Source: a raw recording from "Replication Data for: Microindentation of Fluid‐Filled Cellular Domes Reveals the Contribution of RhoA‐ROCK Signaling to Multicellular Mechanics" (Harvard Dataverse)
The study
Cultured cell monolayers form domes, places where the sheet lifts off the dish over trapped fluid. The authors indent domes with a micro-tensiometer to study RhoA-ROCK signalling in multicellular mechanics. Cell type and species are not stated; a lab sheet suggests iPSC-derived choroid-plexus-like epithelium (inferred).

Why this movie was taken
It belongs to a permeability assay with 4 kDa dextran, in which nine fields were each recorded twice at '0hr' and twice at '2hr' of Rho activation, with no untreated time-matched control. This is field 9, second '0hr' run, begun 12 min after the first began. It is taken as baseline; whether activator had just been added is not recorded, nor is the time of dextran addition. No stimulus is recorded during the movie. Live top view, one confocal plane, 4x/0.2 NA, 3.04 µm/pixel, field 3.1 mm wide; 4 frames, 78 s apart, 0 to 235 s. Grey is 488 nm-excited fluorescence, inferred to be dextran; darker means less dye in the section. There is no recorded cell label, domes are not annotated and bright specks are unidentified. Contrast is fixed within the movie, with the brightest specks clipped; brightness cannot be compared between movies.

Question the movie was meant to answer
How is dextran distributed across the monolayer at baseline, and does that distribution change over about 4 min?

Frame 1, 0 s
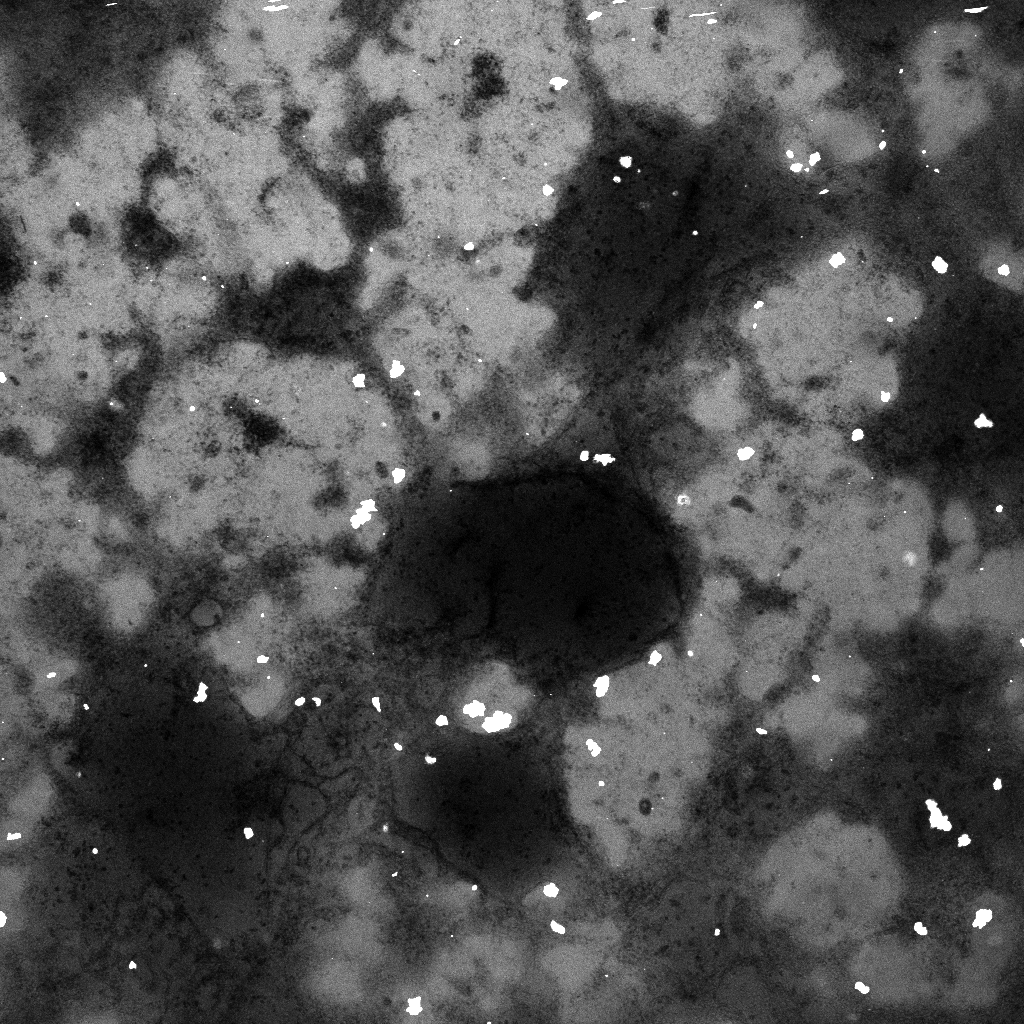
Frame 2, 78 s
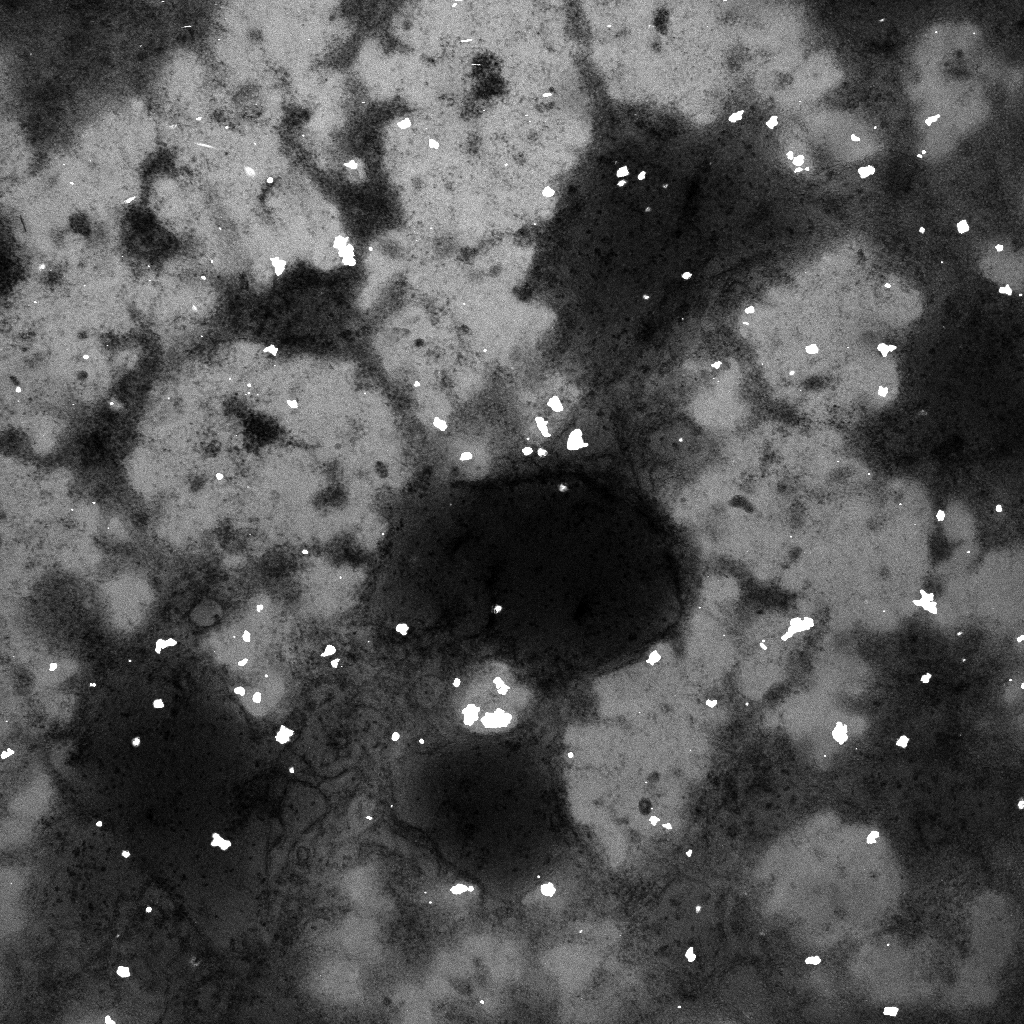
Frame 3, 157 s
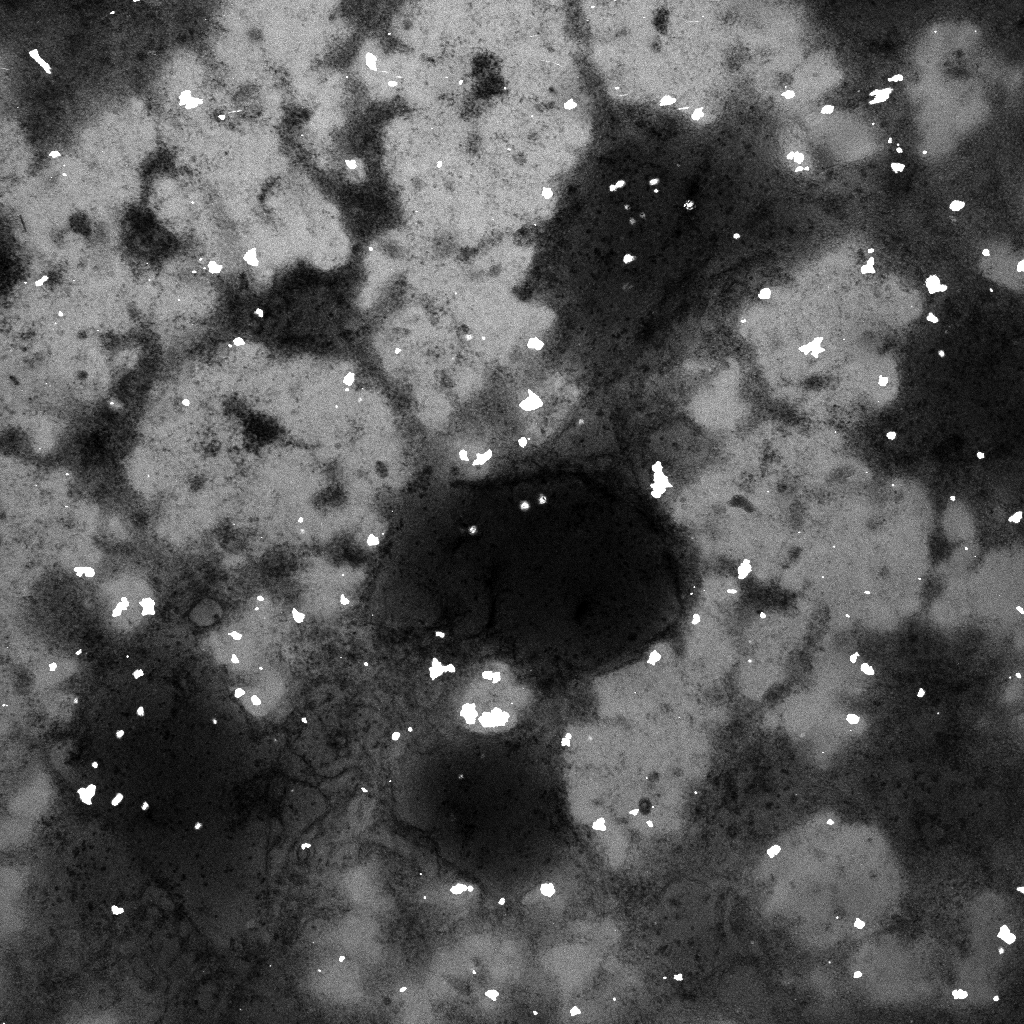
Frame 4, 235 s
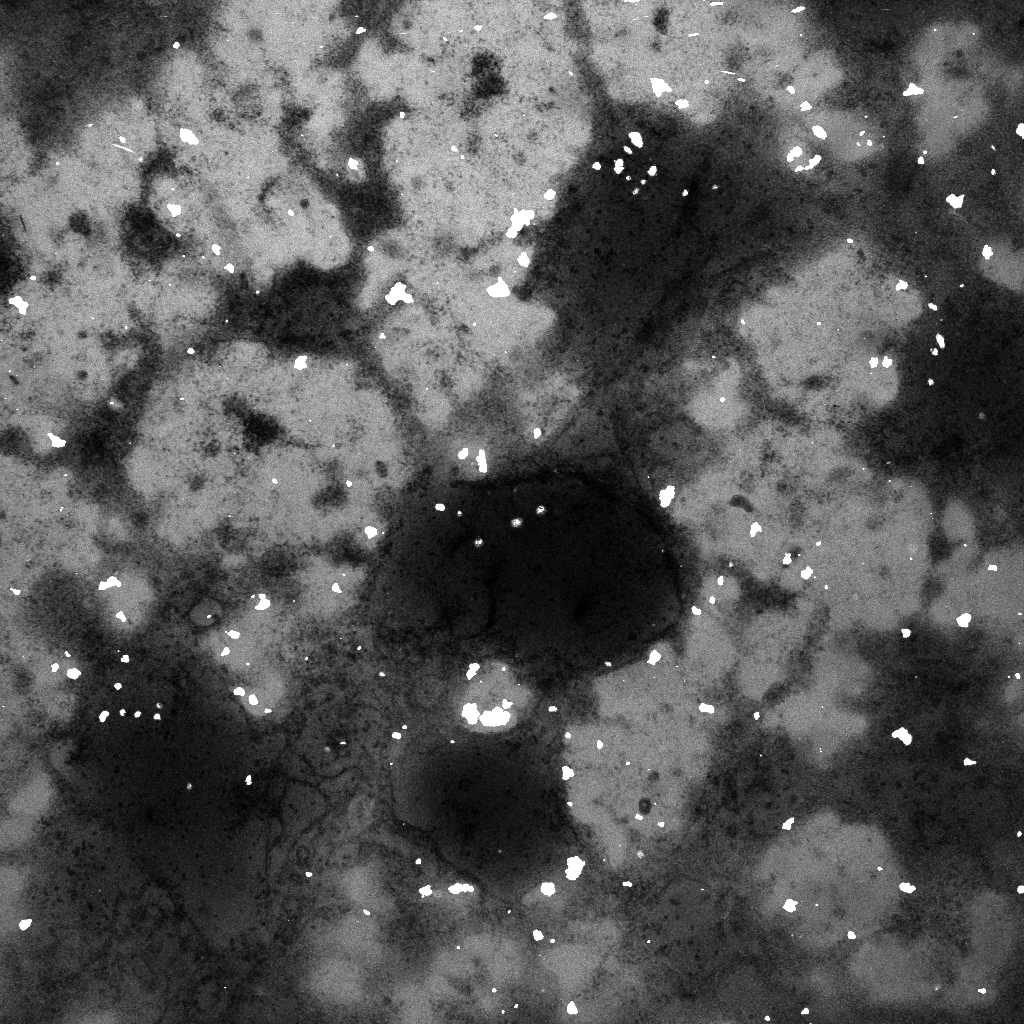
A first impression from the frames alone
Both dye-rich and dye-poor compartments bulge outward: possible leaky and sealed blisters side by side. Seen: many dye-rich pools have convex, lobed outlines separated by narrow dark seams, and the central dye-poor compartment is also convex. If all the pools were simply medium over low-lying sheet, and only dark areas were domes, one might expect the pools to be concave gaps between rounded dark domes. Inference: some pools may be fluid-filled blisters that dextran had already entered before recording, with the seams as attached sheet, while the central compartment stayed sealed. That would make permeability differ between compartments under one sheet. The outlines hold for 235 s, so any filling came earlier or is slow. Convex outlines could also come from colony or cell-layer shape.

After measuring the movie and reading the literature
Bright dye pools look like open hollows
The lobed bright dye patches beside the dark domes are real and stable, but 9 of 12 are equally bright within 10% and all of them gain drifting debris, so open hollows filled with the bathing medium explain them better than leaky blisters, although depth was never imaged.

Whether the dye lies above or below the cell sheet cannot be tested here: there is no z-stack, membrane label or bleach recovery. What follows weighs indirect evidence.

Epithelial sheets that pump fluid beneath themselves lift into domes. With dextran in the bath, a sealed dome should be a dark hole, and low-lying sheet should be covered by bright medium. The finding asks whether some bright patches are themselves blisters that leaked, because they bulge like the dark compartment.

The patches are real and static. Their bulging is weak: 54-57% of the bright border is convex, and the large pools are lobed. Random textures with the same grey levels and spectrum give the same convexity. Where a mid-grey level separates bright from dark, both extremes tend to form rounded islands, so thresholding alone can produce the outlines, and shape does not show which side is under pressure.

Brightness says more. After flattening with other fields, 9 of 12 pools agree within 10%; 3 of 12 are low, including the lower-right pool named in the finding, all near the right or lower edge. A shared bath explains the nine most simply, although fully equilibrated blisters would look the same. Nothing fills selectively: bright, mid and dark all rise about 5%, probably instrumental or bath-wide (inference).

Drifting specks act as accidental tracers. In this field 253 of 402 lie over bright areas, where random placement predicts 159; the excess holds in 6 of 6 movies. All 17 bright pools gained new specks, the named pool at about the usual bright-area rate. One small pool between dark domes holds a heap against its wall. Open pits should behave so. Several results weaken this: specks may rest on a low roof, a fixed cut-off favours bright areas, the deficit over dark is weak in fields 8 and 6, and speck sharpness, which suggests a higher dome roof here, reverses in field 1.

Other fields show the same arrangement. In field 3 bright is the continuous background, and its pattern persists about 3 h, though gain and treatment changed and one dark area brightened.

Ordinary relief is the best reading: dye-excluding domes, partly raised seams and open hollows (about 83%, inferred). Cell-free gaps (9%) and pre-filled blisters (8%) are not excluded. The source paper could not be opened; the record is silent. The nearest paper opened, PMC10690596, describes fluid-filled domes in a confluent sheet; the passages returned show no dextran partition. 'Already known' refers to dome-and-valley relief, not to this exact picture in print. Nothing biological is left as new.

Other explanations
1. Some pools are blisters already equilibrated with dextran (first reader), about 0.08. For: a fully equilibrated blister would match the bath, so equal brightness cannot exclude it; 3 of 12 pools are low and could be part-filled; pool 14 has a blurred edge (16.9 px against 11.5-15). Against: pool 14 gains specks at the bright-area rate, rises 3.3% with its neighbours (3.4% in nearby pool 4), and lies near a dim corner; no selective filling in 235 s.
2. Cell-free gaps open to medium, about 0.09. For: bright, some smooth. Against: most pools carry dark cell-sized texture (0.06-0.07), whose identity as cells is unproven.
3. Convex look is geometry of a three-level image: a matched random texture reproduces it. Combines with the best explanation.
4. Drift or repeated frames: excluded. Vignetting makes part of the raw differences (98-156 raw; the five largest become 129-134). Class maps use a median over 4 frames; drift under 0.4 px means this cannot create the pools. Single-plane sectioning and thresholding do create the apparent outlines, and the clipped contrast hides true speck brightness.

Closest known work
Nearest opened: PMC10690596 (passages): domes enclose a fluid lumen between monolayer and substrate, and local loss of integrity is a presumed cause of contraction. Same: domes in a confluent sheet. Differs: AFM mechanics; no dextran result in the passages returned.
PMC10329037 (passages): MDCK domes delaminate by osmolyte pumping. Same: domes beside attached sheet. Differs: engineered footprints; no dye partition in the passages.
PMC10092640 (passages): uneven layer architecture, micrometre scale, no dye.
PMC2250804 (passages): endothelial domes over neutrophils; only the word is shared.
Left as new: nothing biological; only a description of dye and speck distribution.

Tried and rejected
Outline shape as a test of pressure: the null gives the same convexity.
Selective filling: none; all classes rise about 5%.
Excess brightness of small pools: mixed between fields and within flat-field error.
Texture as a marker of cell-free gaps: ranges overlap.
Speck sharpness as a height test: holds in this field but reverses in field 1, so it is only weak support.
Edge width of pool 12 could not be measured. Medians are quantised, so means were used in a check. Specks were judged by mask overlap, not tracked.

